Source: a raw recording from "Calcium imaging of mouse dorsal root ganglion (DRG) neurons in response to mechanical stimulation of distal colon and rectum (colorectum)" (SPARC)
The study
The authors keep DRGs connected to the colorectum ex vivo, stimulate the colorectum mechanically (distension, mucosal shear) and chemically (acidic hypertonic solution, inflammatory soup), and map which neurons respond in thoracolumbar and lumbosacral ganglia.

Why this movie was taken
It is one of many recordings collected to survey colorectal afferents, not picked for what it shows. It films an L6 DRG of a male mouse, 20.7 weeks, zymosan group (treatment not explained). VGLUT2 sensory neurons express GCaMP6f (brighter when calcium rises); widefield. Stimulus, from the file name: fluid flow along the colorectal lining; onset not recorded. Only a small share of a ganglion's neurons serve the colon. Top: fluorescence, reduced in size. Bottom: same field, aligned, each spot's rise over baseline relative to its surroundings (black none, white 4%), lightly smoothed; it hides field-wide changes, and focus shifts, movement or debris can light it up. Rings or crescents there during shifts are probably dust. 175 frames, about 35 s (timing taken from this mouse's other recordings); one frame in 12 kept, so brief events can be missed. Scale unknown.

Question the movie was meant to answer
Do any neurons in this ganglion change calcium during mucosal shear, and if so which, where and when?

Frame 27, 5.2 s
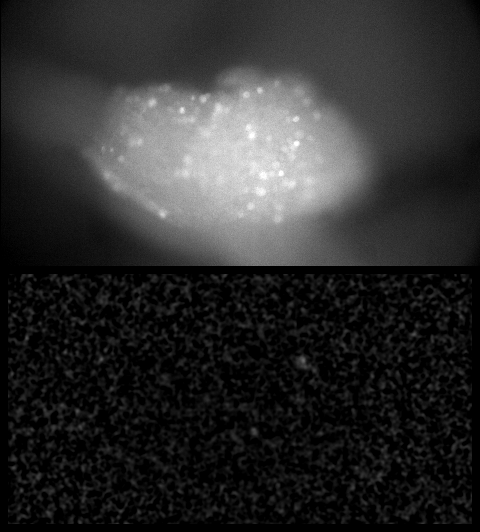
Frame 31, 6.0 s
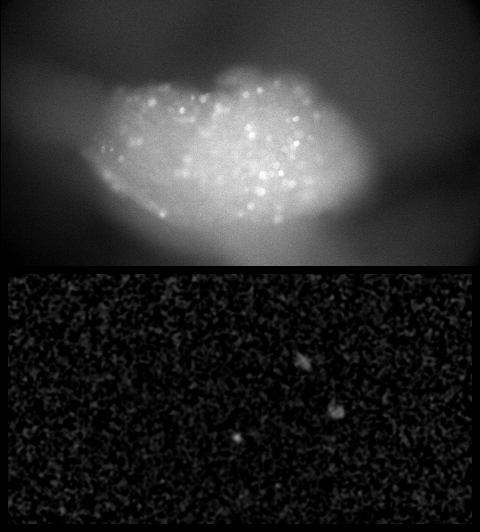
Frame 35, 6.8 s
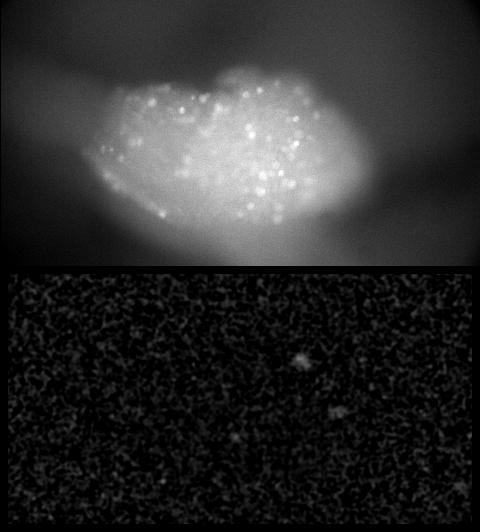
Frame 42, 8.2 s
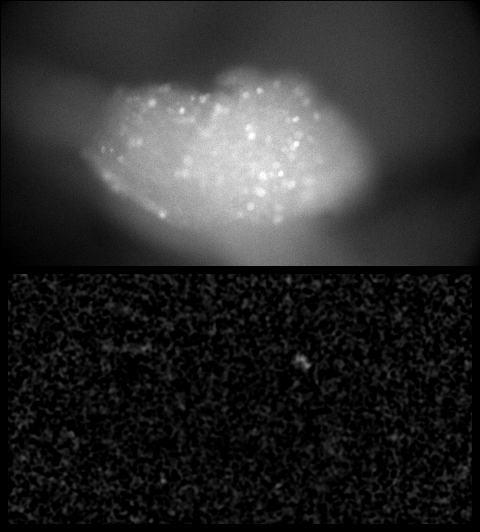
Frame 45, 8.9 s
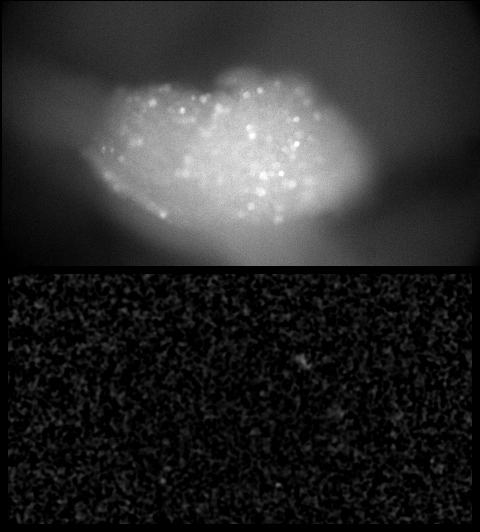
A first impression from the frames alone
One neuron keeps its calcium raised between the two tissue shifts, apart from a brief lull, and only then. Frames: the first trace is at 5.0 s, just after the ganglion jerks at 4.8 s. The signal peaks near 6.4-7.0 s, sags, fluctuates, and is gone by about 27.8 s, just after the tissue moves back at 27.0-27.2 s. No signal appears at this place before or after. Earlier notes report the same cell in a second shear recording and on all four steps of probable distension. Established knowledge: slowly adapting afferents fire throughout a held stimulus, and afferents driven by both shear and stretch are classed as muscular-mucosal. Inference: this is the best candidate here for a slowly adapting colorectal afferent. The caveat is that the tissue stays displaced over the same interval, so a position effect has the same on and off times. The sag, the pause and the return argue against a fixed offset.

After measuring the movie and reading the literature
A gut neuron stays active during fluid flow
One sensory neuron in this mouse ganglion was active, with pauses, through about 22 seconds of probable fluid flow in the colon, and what looks like the same cell fired on each of four probable stretch steps in two other recordings, as expected of a known class of colon nerve cell.

The question was whether one dim, blurred neuron near the upper right margin of an L6 ganglion stays active through mucosal shear, or whether tissue displacement makes it look so. The limits come first: flow and pressure were not logged and no nerve block was done. This is one cell in one mouse.

In the main movie the cell rises at 5.2 s and falls at 26.3 s at half maximum, averaging 1.46% above baseline; 250 regions elsewhere have sd 0.19 and maximum 0.63. Taken alone this is not safe. Of five spots with a strong plateau, four show no lull, and three of those end with the tissue shift. Two specks on the target itself behave that way. After regressing out shift, sharpness and field brightness, the target only just exceeds the best of 300 null regions (0.69 against 0.63). What separates it is the lull: only the target falls at 16-18 s, its disc drops to 0.4% while the specks stay up, and the range of its signal exceeds all 300 null regions. The ganglion also lies further from its start after 27 s than before, when the signal is gone.

The dataset's other movies carry the case. A second shear run, sharper here, shows 4.43% from 6.4 to 28.2 s. In two probable distension runs the cell rises on 8 of 8 steps. Timing taken from one run predicts the other after the confounds are removed (0.58 and 0.59, null maxima 0.46 and 0.41). One Lyr1 gap is not fully quiet (0.55%) and the first Lyr1 step is brief. Decay is near 1 s in 4 of 4 movies.

Processing: traces come from the top panel, so the display panel's filter did not make them. Reduction in size and keeping one frame in 12 could hide brief spikes and short pauses, but would not create a plateau. Alignment errors and focus do create plateaus at specks, as shown. Local normalisation hides field-wide change.

Best explanation: an afferent that meets the authors' muscular-mucosal rule, shear plus all four steps, active with pauses. Slow adaptation is inferred from calcium; firing rate is not measured. Whether flow or accompanying pressure drives it is untested, since the same columns deliver both.

The nearest opened paper, PMC6513768, already reports this class as 18.4% of L6 colorectal afferents. What remains is a single cell's interrupted time course during shear, in 2 of 2 runs, with pauses at different times and no known cause. It is a clean example of a known kind of cell.

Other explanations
1. Pure focus or displacement effect, about 4%. For: 3 lull-free spots share the on and off times; in main, regression leaves only a narrow margin (0.69 against 0.63); displacement explains R2 0.82 of the second shear trace, where it coincides with the stimulus. Against: the disc falls to 0.4% while specks stay up; no signal after 27 s although the tissue is further displaced; disc against dx, dy in the on phase 0.18 and 0.01; distension steps survive regression.
2. The cell is real but senses pressure or contraction that comes with the flow, about 25%. For: the same hydrostatic columns deliver both stimuli and it answers 8 of 8 steps. Against: nothing in these data. The authors' rule would still call it muscular-mucosal.
3. Spontaneous activity, about 3%. Against: quiet before and after in 4 of 4 movies and locked to steps in 2 of 2 distension runs.
4. Two neighbouring neurons in different focal layers, about 7%. Against: positions agree within a few pixels given the 1-4 px registration offset between runs; not excluded.
Rival 2 concerns the stimulus, so it overlaps with the best explanation.

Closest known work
Nearest opened paper: PMC6513768 (Guo 2019; passages opened). Same: preparation, stimuli and class; 18.4% of L6 colorectal afferents are muscular-mucosal; Figure 3B,C by caption shows responses to distension and shear. Differs: 27-s recordings, and no description in the passages read of adaptation or pauses during shear. Left as new: only the time course of one cell during shear, plateau with pauses.
PMC7991386 (passages opened): same class definition, two focal planes, movement artefacts. Differs: sorts cells by class without describing the time course within a stimulus.
PMC3791392 (abstract only, not opened): stretch-activated firing of mouse rectal afferent endings; endings, not somata.
PMC6288476 (abstract only, not opened): review of colorectal afferents.

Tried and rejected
- That the plateau is only a focus effect, since two specks and distant spots share its on and off times. Rejected by the separate disc fit, the lull, the sharper Lyr1 repeat and the cross-run step test.
- That Lyr1 and Lyr2 are simultaneous planes of one trial. Active cell C has different time courses in the two and tissue jerks differ by a few frames; treated as separate trials.
- Displacement regression as decisive in the shear runs. Not decisive, as displacement and stimulus coincide.
- The nominal p value for the lull, because frames are autocorrelated; replaced by the ROI null.
- ROIs copied from main to Lyr1 missed the target; re-centred from response maps, which favours the target in effect size but not in step timing.
- The other mouse's movie was only viewed and is not evidence.

